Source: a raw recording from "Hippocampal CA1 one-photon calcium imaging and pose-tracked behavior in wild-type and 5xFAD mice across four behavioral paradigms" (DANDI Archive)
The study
A collection of miniscope recordings from hippocampal CA1 of wild-type and 5xFAD (Alzheimer's model) mice in open fields and a contextual fear task, made for asking how CA1 cells represent place, movement, objects and context across days, genotypes and treatments.

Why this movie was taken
It is one recording of many, not chosen for its content. Mouse F04, a freely moving 11-month-old 5xFAD male, is in its first 5-min exposure to the chamber, a week before any shock or injection in this task. Dorsal CA1 is imaged by one-photon miniscope through a GRIN lens; virally expressed GCaMP6s brightens as calcium rises. Left: fluorescence, fixed contrast. Right: local dF/F above each pixel's 30th percentile, diffuse background removed, black 0 to white +24.6%; field-wide changes show only on the left. Pixels 2.5 µm. The 59.43-s clip starts 41 s into the session; 178 frames, each averaging 10 raw frames (about 0.34 s), so fast events are blurred. Rigid motion correction; bleaching uncorrected. The animal is not shown. Scored freezing: 0.9-4.3, 4.8-6.2, 7.5-11.8, 14.2-15.7, 19.9-22.0, 26.1-27.2, 28.8-30.4, 34.2-35.8, 37.0-38.3, 40.3-41.8, 42.9-45.5, 51.9-54.2, 57.1-58.4, 59.1-59.4 s. Body motion index is highest at 22-26 s.

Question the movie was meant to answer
Which spots in the CA1 field change in calcium signal, when, and does this relate to movement or freezing?

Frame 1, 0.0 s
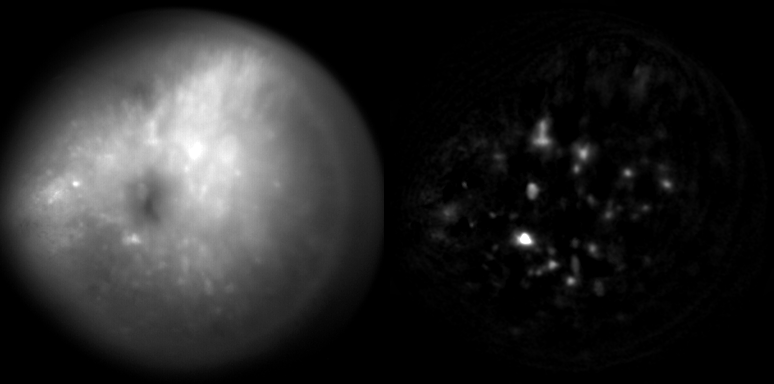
CA1 pyramidal cells fire sparsely: at a given place or in a given context, a small subset emits spike bursts while most stay quiet, held in check by local interneurons. Each burst opens voltage-gated calcium channels, and GCaMP6s reports the calcium rise with a decay lasting a second or more, so a lit cell may have fired shortly before. The indicator's CAG promoter is not cell-type specific, so some lit cells may be interneurons or glia. Here a 5xFAD mouse, at an age when this line carries heavy amyloid and, in slices from the same line, CA1 pyramidal cells have been found hyperactive [PMC8204558], meets a chamber for the first time. With no shock yet given, scored freezing means pausing, not learned fear. The recording can test whether particular cells follow those pauses or movement.

The network is now in a sparse state, just before the first scored pause. One cell-sized source beside the dark central patch exceeds the dF/F ceiling, and perhaps one or two dozen others are weakly elevated, probably mostly somata; the elongated ones may be overlapping cells or dendrites. The clustered bright points at the field's edge show little dF/F, so their brightness is mostly baseline, perhaps strong expression or autofluorescence. The streaked bright band probably sums out-of-focus neuropil and processes. The dark patch could be a vessel or unlabelled tissue; this frame cannot identify plaque.

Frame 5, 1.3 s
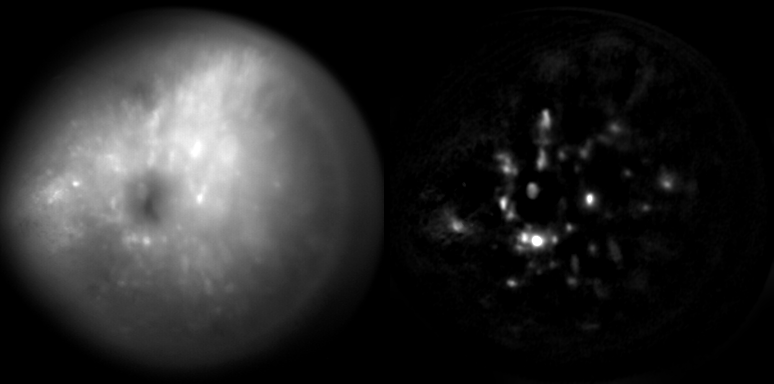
The active ensemble is turning over: a new set of CA1 cells bursts while calcium in the earlier set is cleared. The initially brightest cell dims, and its immediate neighbour appears at 1.0 s and passes the dF/F ceiling by 1.3 s, so this is a handover between separate sources. Another neighbour rises at 0.3 s, peaks near 0.7 s and fades. Across the dark patch, an isolated cell switches on abruptly at 0.7 s and stays bright, also standing out in raw fluorescence. Fast rise and slower decline fit GCaMP6s following spike bursts.

More sources light around the patch at 1.0-1.3 s, as the pause scored from 0.9 s begins. Recruitment had started earlier, so pausing alone cannot explain it; changing position, speed or sensory input could contribute, and one transition cannot separate them. Slight tissue movement could exaggerate signal at the patch's edge. The oval source inside the patch barely changes, so, contrary to my first reading, it may not be a bursting soma.

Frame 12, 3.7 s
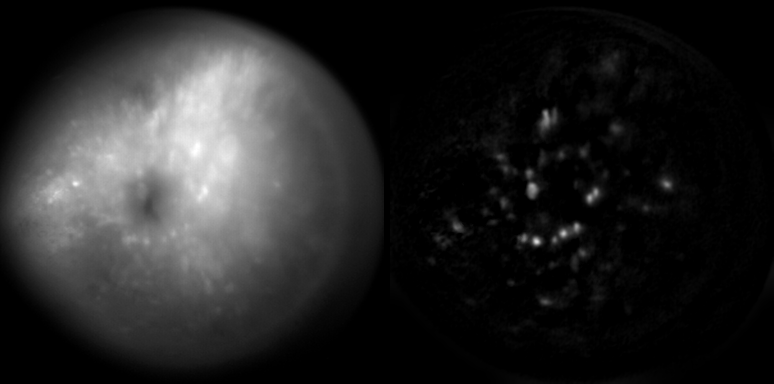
CA1 keeps exchanging its active members during a single scored pause, while the earlier responses decline. The strongest cell beside the dark patch stays above the dF/F ceiling until about 2.0 s, then fades over more than a second, as expected when its burst ends and GCaMP6s slowly releases calcium. Along the same border, one source flares at 2.0 s, another brightens by 2.7 s and wanes by 3.4 s, and a third appears between them at 3.7 s. This out-of-order recruitment argues against a wave spreading cell to cell and favors individually driven bursts.

Across the patch, the isolated cell dims as an immediate neighbor emerges at 3.0-3.4 s, and both are visible in raw fluorescence. An elongated source above the patch gains a parallel partner at 3.0 s.

Pausing therefore does not hold one fixed ensemble active. Awake replay during sharp-wave ripples is possible, but these averaged frames cannot resolve it, and head movements or sensory input could also recruit cells.

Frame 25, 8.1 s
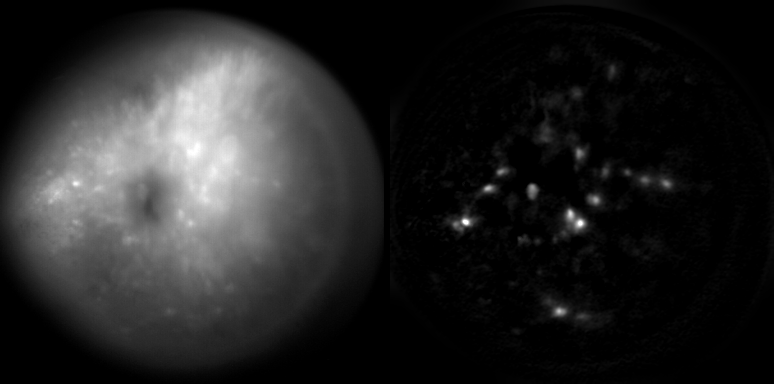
CA1 passes through a quieter stretch, then recruits a largely different set of cells. Along the dark patch's lower border, one cell flares past the dF/F ceiling at 4.0 s and another peaks at 5.0 s. By 6.0-6.7 s that row holds only a modest, nearly even signal, probably lingering calcium and weak firing, and it has mostly faded by 8.1 s. The new responses are strongest in an adjacent pair beside the patch, a cell toward the bright-point cluster and another far below. The pair is barely detectable at 7.4 s, strong by 7.7 s and visible in raw fluorescence at 8.1 s, so it probably burst within those few tenths of a second.

This switch straddles the move from activity to the pause scored from 7.5 s. The cluster-side signal first appears in the frame whose averaging window contains that onset, so the order of the two cannot be settled. The 4.8-6.2 s pause brought no comparable recruitment, so pausing alone is again a poor explanation; a new position or view is possible. The row fades smoothly over two to three seconds while the tissue stays registered to within about half a micrometre, so its decline reads as calcium clearance despite faint mottling. The oval source's steadiness supports a slow or non-spiking origin.

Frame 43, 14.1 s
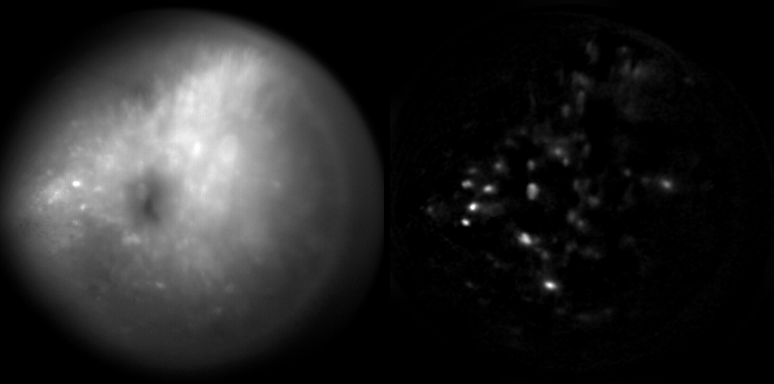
CA1 activity splits into two time courses: brief responses around the dark patch and a sustained group toward the bright-point cluster. The adjacent pair fades by 10.1 s. The lower-border cell that dominated at 1.3-2.0 s fires again, nearing the dF/F ceiling at 9.1-10.1 s, then declines over about two seconds, as GCaMP6s would after firing stops. The network is therefore reusing members, not only replacing them.

The cluster-side cell dims by 10.1 s and is bright again at 11.1 s, so it probably burst anew. Its neighbour is bright by 10.1 s, also in raw fluorescence. With two more cells, one of them the brightest of the clustered points, they form a row that stays elevated through 14.1 s, most likely kept up by repeated firing, since a single burst's calcium should largely clear by then.

This row forms during the pause and outlasts its end at 11.8 s, so it tracks neither pausing nor activity alone; lasting input tied to position or view is one possibility. By 13.8 s two other sources light up within one frame: the cell at the patch's lower border that was brightest when the clip began, and one farther below. Both precede the next scored pause at 14.2 s, so pausing did not trigger them.

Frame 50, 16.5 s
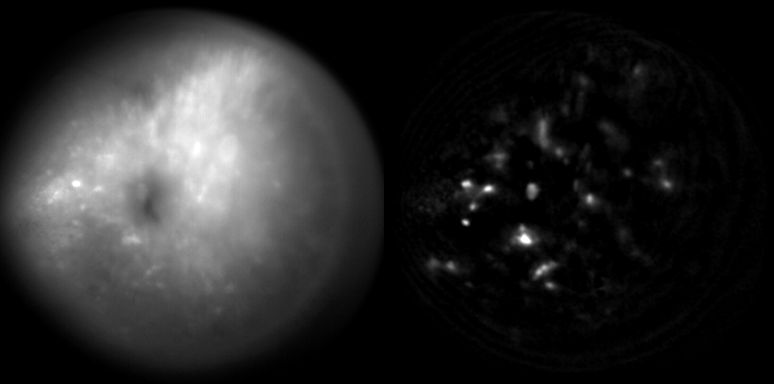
CA1 adds cells during this pause and again as the mouse resumes moving, several of them firing for a second time. Just above the far-below cell, a two-lobed source appears at 14.4 s and passes the dF/F ceiling at 14.8 s, probably two touching somata or one irregular cell. Faint rays around it may be dendrites sharing its calcium rise. It then fades over more than a second, while the far-below cell steadily declines. Across the patch, the isolated cell that fired at 0.7 s switches on again between 14.4 and 14.8 s, also in raw fluorescence, and wanes by 16.5 s.

The cluster-side row now splits: its lower two cells dim while its upper two brighten at 16.1-16.5 s, so my earlier "sustained group" is better read as separately driven neighbours. The cell at the patch's lower border weakens, then surges at 16.5 s, probably with a new burst.

These last gains follow the pause's end at 15.7 s and could reflect movement-related input. The whole field also brightens by about 5% at 16.1 s, from neuropil or an imaging change, and ripples appear at its edge, leaving the newly lit elongated source uncertain.

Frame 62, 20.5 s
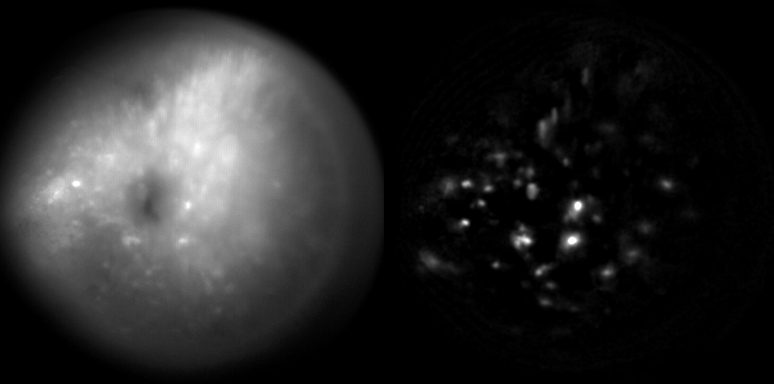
CA1 shifts its strongest activity across the dark patch as the mouse goes from moving to pausing. The cell at the patch's lower border keeps strengthening through 17.8 s, stays above the dF/F ceiling to about 19.1 s, then fades. Its decline exposes a close neighbour at 19.1-19.8 s, so part of that glow came from a second source. Sustained calcium here during movement probably reflects repeated firing.

Across the patch, one cell rises at 17.8 s and weakens by 18.5 s. By 19.1 s a brighter neighbour and another cell farther below are lit; both dip at 19.8 s and surge by 20.5 s, also in raw fluorescence. This suggests two bouts of firing with shared input. The first precedes the pause at 19.9 s and the second falls inside it, so pausing did not start their recruitment but might accompany its renewal.

The elongated source stays lit through 18.5 s, making real calcium activity likelier than I suggested. Several streaks and a spot above the oval source appear together at 19.1 s, so a focus shift may contribute there.

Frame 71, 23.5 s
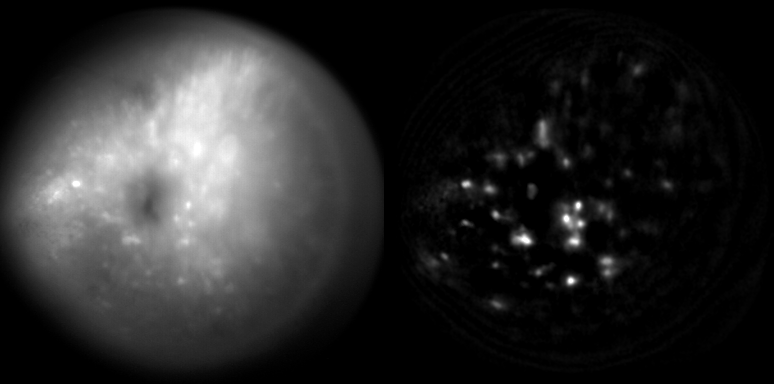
CA1 changes its active set as the mouse goes from pausing to its most vigorous movement. Across the dark patch, the upper of the two recently lit cells peaks around 20.8 s and is much weaker by 23.5 s, while the lower one fades from 20.5 s. These slow, unequal declines suggest that their shared bout was ending. The pair at the patch's lower border strengthens by 22.2 s and stays bright, so its activity spans the pause's end at 22.0 s.

After movement resumes, a cell below the patch switches on between 22.5 and 22.8 s. By 23.5 s, two more cells light between the fading ones, and another pair appears farther from the patch. The two between are also distinct in raw fluorescence, while nearby sources hold position, favoring new bursts over a tissue shift. Movement-related or place-specific input could drive them; timing alone cannot decide.

The elongated source's sharpening at 22.2 s is less certain, because edge ripples appear with it. As movement builds, raw fluorescence rises across the whole field, by about 9% from 21.5 to 23.5 s, not just in the streaked band. Summed neuropil input could do this, but a shared rise that reaches the field's rim could also be optical or mechanical.

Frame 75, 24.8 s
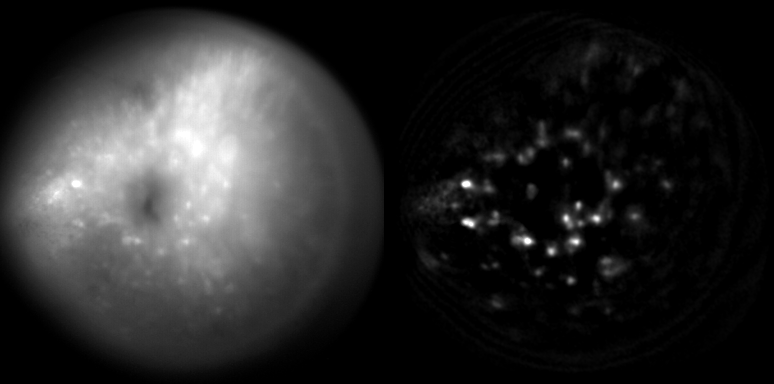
CA1 exchanges active cells within one stretch of vigorous movement, so movement alone does not hold a fixed ensemble on. The group across the dark patch dims steadily after 23.8 s, as does the cell below it that lit at 22.5-22.8 s, consistent with firing that has stopped or slowed while GCaMP6s decays. The pair at the patch's lower border declines less, suggesting that at least one of its cells keeps firing.

A cell between that pair and the fading group rises gradually from 23.8 s. By 24.5 s two more cells have appeared beyond the group. The lowest cell of the cluster-side row, which first fired near 7.4 s, surges past the dF/F ceiling by 24.8 s, also in raw fluorescence. Their scattered, staggered onsets, with neighbours staying in place, favour separately driven bursts. A moving mouse's changing position or view could supply that drive, but its path is not shown.

The brightest clustered point, the row's upper cell, also gains signal at 24.8 s, but surrounding speckle strengthens too, so tissue motion may contribute there. The oval source inside the patch, steady since the start, has lost about half its signal since 21.5 s. That drop during the strongest movement suggests a change of focal plane or a slow calcium decline.

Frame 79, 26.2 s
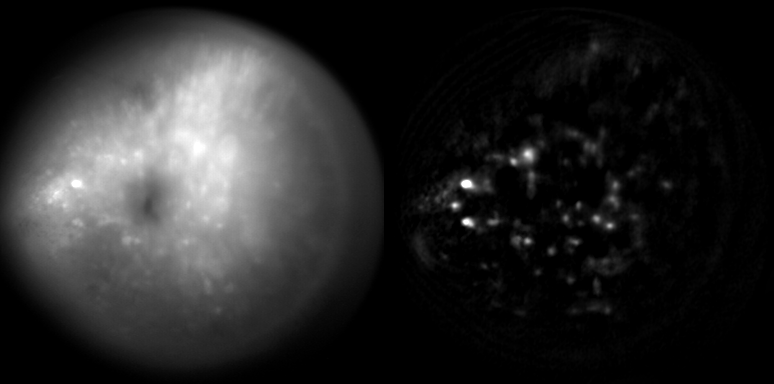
CA1's active set moves to the dark patch's upper border as vigorous movement winds down. A cell there brightens at 25.2 s, is strongest around 25.5-25.9 s and is also visible in raw fluorescence, while a small neighbour joins at 25.5 s, suggesting new bursts. The lower-border pair and the group across the patch keep losing signal, as expected when firing stops and GCaMP6s decays. Beyond that group, one cell emerges at 25.5 s and another at 25.9 s. The cluster-side cell stays above the dF/F ceiling, probably through continued firing. These onsets all precede the pause scored from 26.1 s, so pausing did not trigger them.

Two sources remain uncertain. The brightest clustered point stays past the ceiling and a second point joins at 25.2 s; their persistence makes brief jitter less likely, but a lasting focus shift could still mimic calcium. The oval source becomes a thin streak toward the newly lit cell, perhaps its dendrite or slight tissue displacement.

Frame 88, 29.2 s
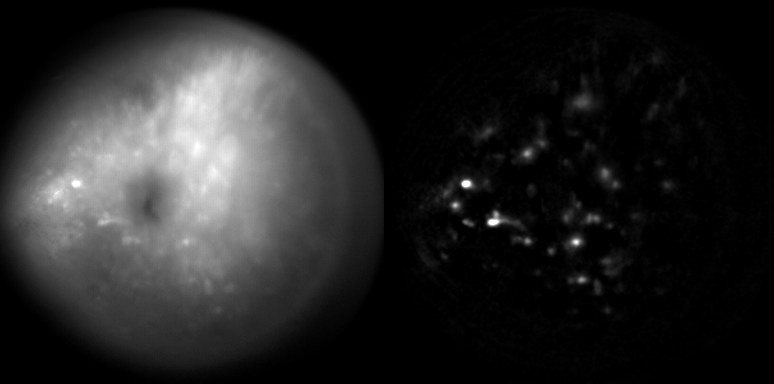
CA1 spends one pause mostly clearing old calcium, then recruits new cells around the next. The cluster-side cell fades from 26.9 s and is weak by 28.9 s, as expected once its firing stops. The upper-border cell also dims, regains some signal at 28.2 s as another neighbour joins, then declines.

A cell between the cluster and the dark patch bursts between 28.2 and 28.9 s, passing the dF/F ceiling where a faint ring had appeared by 27.2 s. A curved process lights with it, and both show in raw fluorescence, so this is probably a neuron with a dendrite in the imaging plane. A far-below source peaks earlier, at 28.2 s, while a cell below the patch and a pair across it strengthen through 29.2 s. The far-below rise precedes the pause scored from 28.8 s; the others straddle its start, leaving order unresolved.

The oval source's streak fades and does not return when the upper-border cell rebrightens, weakening my dendrite suggestion. The two clustered points stay bright through movement and pausing, so neither state explains them.

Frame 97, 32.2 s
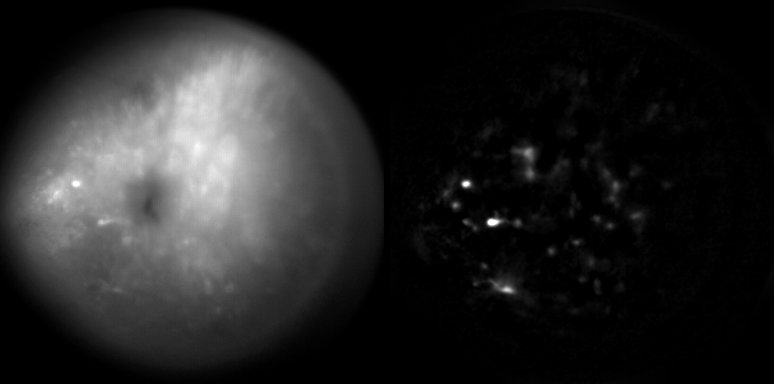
CA1 lets most of the last pause's responses decay, while one neuron stays bright across the return to movement and others join. The cell between the cluster and the dark patch remains past the dF/F ceiling for the whole interval, but raw fluorescence shows what that ceiling hides: its signal climbs in two steps to a peak near 30 s, then falls by about a quarter by 32.2 s. It therefore probably fired in at least two bouts around the pause, and its calcium is now clearing, more slowly than in most neighbours. Its process fades sooner, leaving a small bead that may be a separate cell. The cell below the patch and the far-below source also dim steadily, as when firing stops.

After the pause ends at 30.4 s, the upper-border cell rebrightens by 31.2 s, and a neighbour joins by 31.9 s. A new source far below, on the cluster side, is barely visible at 31.6 s but bright with fanning processes by 32.2 s, and faintly visible in raw fluorescence. One thin process ends in a bead. That quick rise suggests a bursting neuron with dendrites, perhaps an interneuron; an astrocyte is possible but would usually rise more slowly. Movement or position could drive these cells, though faint edge ripples leave the upper-border shape change uncertain.

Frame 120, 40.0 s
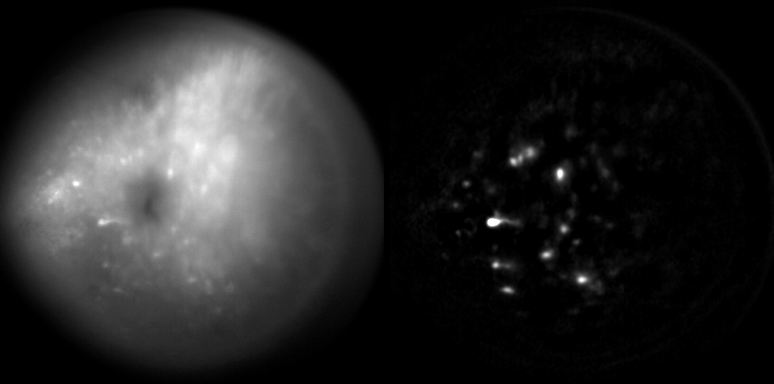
CA1 reuses a few long-lasting and recurring sources here, then recruits a scattered set together while the mouse is active. The cell between the cluster and the dark patch stays past the dF/F ceiling almost throughout, but raw fluorescence shows separate bursts on slow decays: it rises again from 33.6 s, falls by nearly half by 38.3 s, then climbs from 38.6 s as its process relights. Both rises begin between scored pauses, so the signal spans pauses mainly because calcium clears slowly. CA1 hyperactivity is reported in 5xFAD slices [PMC8204558], but one trace cannot show it here.

Two sources beside that cell and one on the patch's upper border light together at 34.2-34.3 s, at a pause's onset, and fade within about two seconds. A winding chain beside the persistent cell lights faintly near 33 s and 37-38 s. The fanning source loses its rays by 34.9 s, then rebrightens at 37.3-37.6 s, so it fired again.

A cell on the patch's upper border switches on within a second, 37.3-37.9 s, inside a pause. At 39.3-39.6 s several cells join nearly together, before the pause scored from 40.3 s: a group above the patch, a cell below the persistent one, and the far-below cell that fired at 28.2 s. The brightest clustered point gradually fades through both states.

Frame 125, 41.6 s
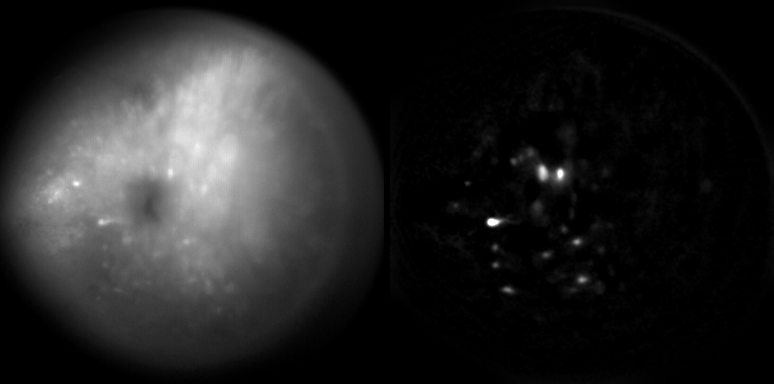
CA1 lets most of its scattered set decay during this pause, but a few cells stay high or join in. The group above the dark patch and the cells lit below it at 40.0 s dim gradually, as expected when GCaMP6s releases calcium after bursts end. The upper-border cell that lit near 37.6 s barely weakens, so it probably keeps firing, or its calcium clears unusually slowly. The persistent cell stays past the dF/F ceiling while its process fades and its body shrinks; its raw signal peaks at 40.3 s and has lost about a fifth by 41.6 s, so the burst near 40 s is waning.

Below the patch, a cell faint at 40.0 s strengthens through 41.0 s and then eases; its rise begins before the pause is scored. A small cell beneath the persistent one joins by 40.6 s. An elongated source beside the upper-border cell is absent at 41.0 s, clear at 41.3 s and stronger at 41.6 s, well inside the pause. It rises as abruptly in raw fluorescence, while its neighbour and the rest of the field stay in place, so a new burst is much likelier than a focus shift, despite a faint glow within the patch.

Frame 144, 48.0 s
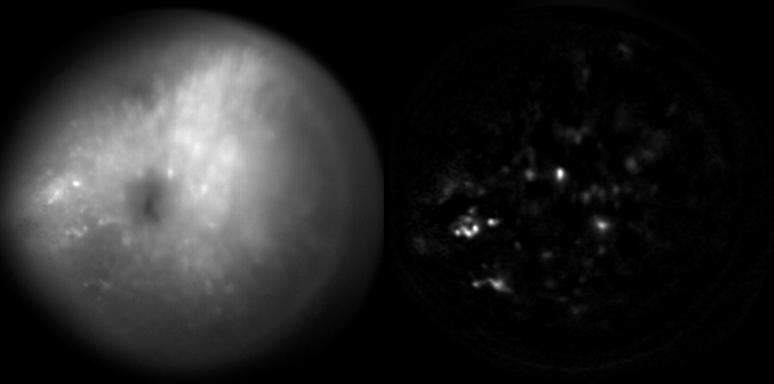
CA1 lets its earlier responses run down during the pause scored from 42.9 s, then activates structures unlike its usual single somata. The elongated source beside the upper-border cell halves in little over a second and fades smoothly by 45.0 s, as a calcium transient should. A far-below cell strengthens around the pause's onset, peaking at 43.0 s, then wanes.

At 46.0 s, about half a second after the pause ends at 45.5 s, a tight curved chain of beads lights beside the persistent cell, and a branched process farther below begins to brighten. Both strengthen by 47.0 s, appear in raw fluorescence and last through 48.0 s, while established cells hold position. The chain is the structure that lit faintly near 33 s and 37-38 s, now much brighter. It may be a winding dendrite or several small cells; swollen neurites surround plaques in amyloid models [PMC4947125], but nothing here identifies one. The branched process overlaps the cell that fanned out at 32 s and ends in the same bead, so it is probably that neuron's process, or a close neighbour, rising more slowly while the original bright body stays dim. Movement-related input might drive both.

The persistent cell finally weakens by 47.0-48.0 s, so it is probably not driving the beads. The upper-border cell stays strong through pause and movement, and a new cell across the patch joins by 47.0 s.

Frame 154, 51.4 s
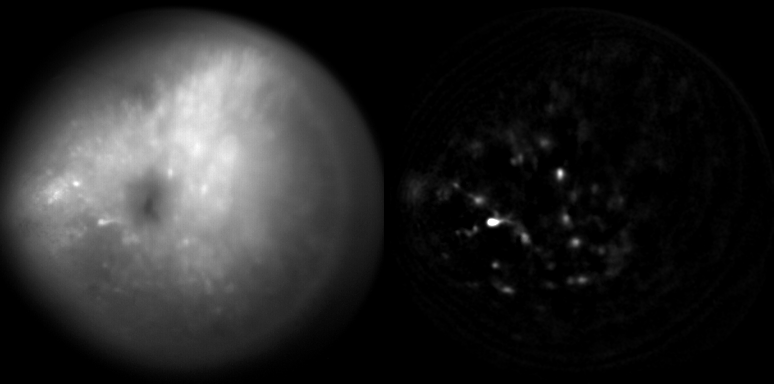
CA1 brings back a set of cells it used nine seconds earlier while the mouse is active, and the persistent cell bursts again. At 48.7-49.0 s the group above the patch, a cell below the persistent one and another below the patch rise together, the last two with faint processes. These are the cells that lit together at 39.3-39.6 s, also between pauses. The repeat suggests shared input tied to a position, view or act the mouse returned to. They decay over seconds, as GCaMP6s would, while the group above the patch shifts from spots to a broken ring, probably adjoining cells fading unequally.

Having weakened by 48.0 s, the persistent neuron climbs past the dF/F ceiling by 49.7 s, lights a process toward the dark patch and also stands out in raw fluorescence. Body and process brightening together suggest bursting that raises calcium in soma and dendrite. It burst just after this set last time too. By 51.4 s the lit path bends to a spot that lit beside it at 34.3 s, so that spot is more likely a neighbouring cell than farther dendrite.

The bead chain dims as this cell surges, supporting separate activity; its faint remnant looks like one winding thread, making a neurite likelier than several cells. The upper-border cell changes little. New sources at 51.4 s precede the pause scored from 51.9 s, so freezing did not trigger them.

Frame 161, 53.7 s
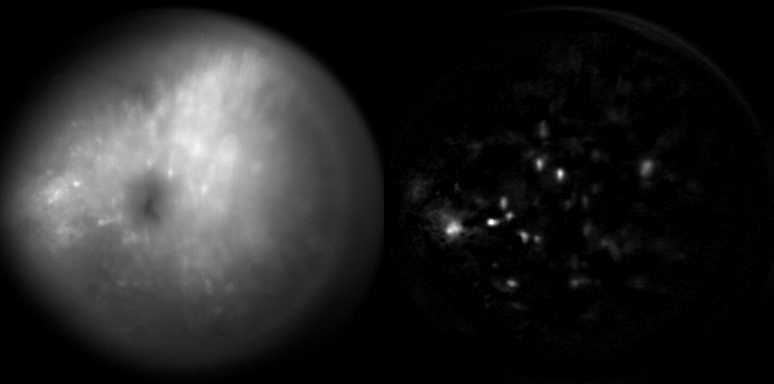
CA1 reactivates, around a pause's onset, cells beside the dark patch that it had lit at the onset of an earlier pause, then lets most of them decay. A spot beside the persistent cell lights by 51.7 s, just before the pause scored from 51.9 s. By 52.0 s a neighbour above it, a pair along the lower border, a partner to the steady upper-border cell and a far-below cell are bright, several also in raw fluorescence. The spot, the brighter of the lower-border pair and the upper-border partner also rose together at 34.2-34.3 s, as another pause began, and weaker signal appeared at these sites near 1.0-1.3 s, again around a pause's onset. Most other pauses brought no such set, so pausing alone does not drive it; arriving at a particular place or stopping there could. An awake sharp-wave ripple could also supply shared input, but these averaged frames cannot resolve one. Faint glow around the patch hints at tissue motion, but decay over more than a second favours calcium.

A bushy, haloed source on the cluster side instead builds from 52.0 to 53.7 s. That slower spread could be an astrocyte or dendrites and neuropil around a neuron. A broad source far across the patch joins at 53.4 s, well inside the pause, probably an out-of-focus cell.

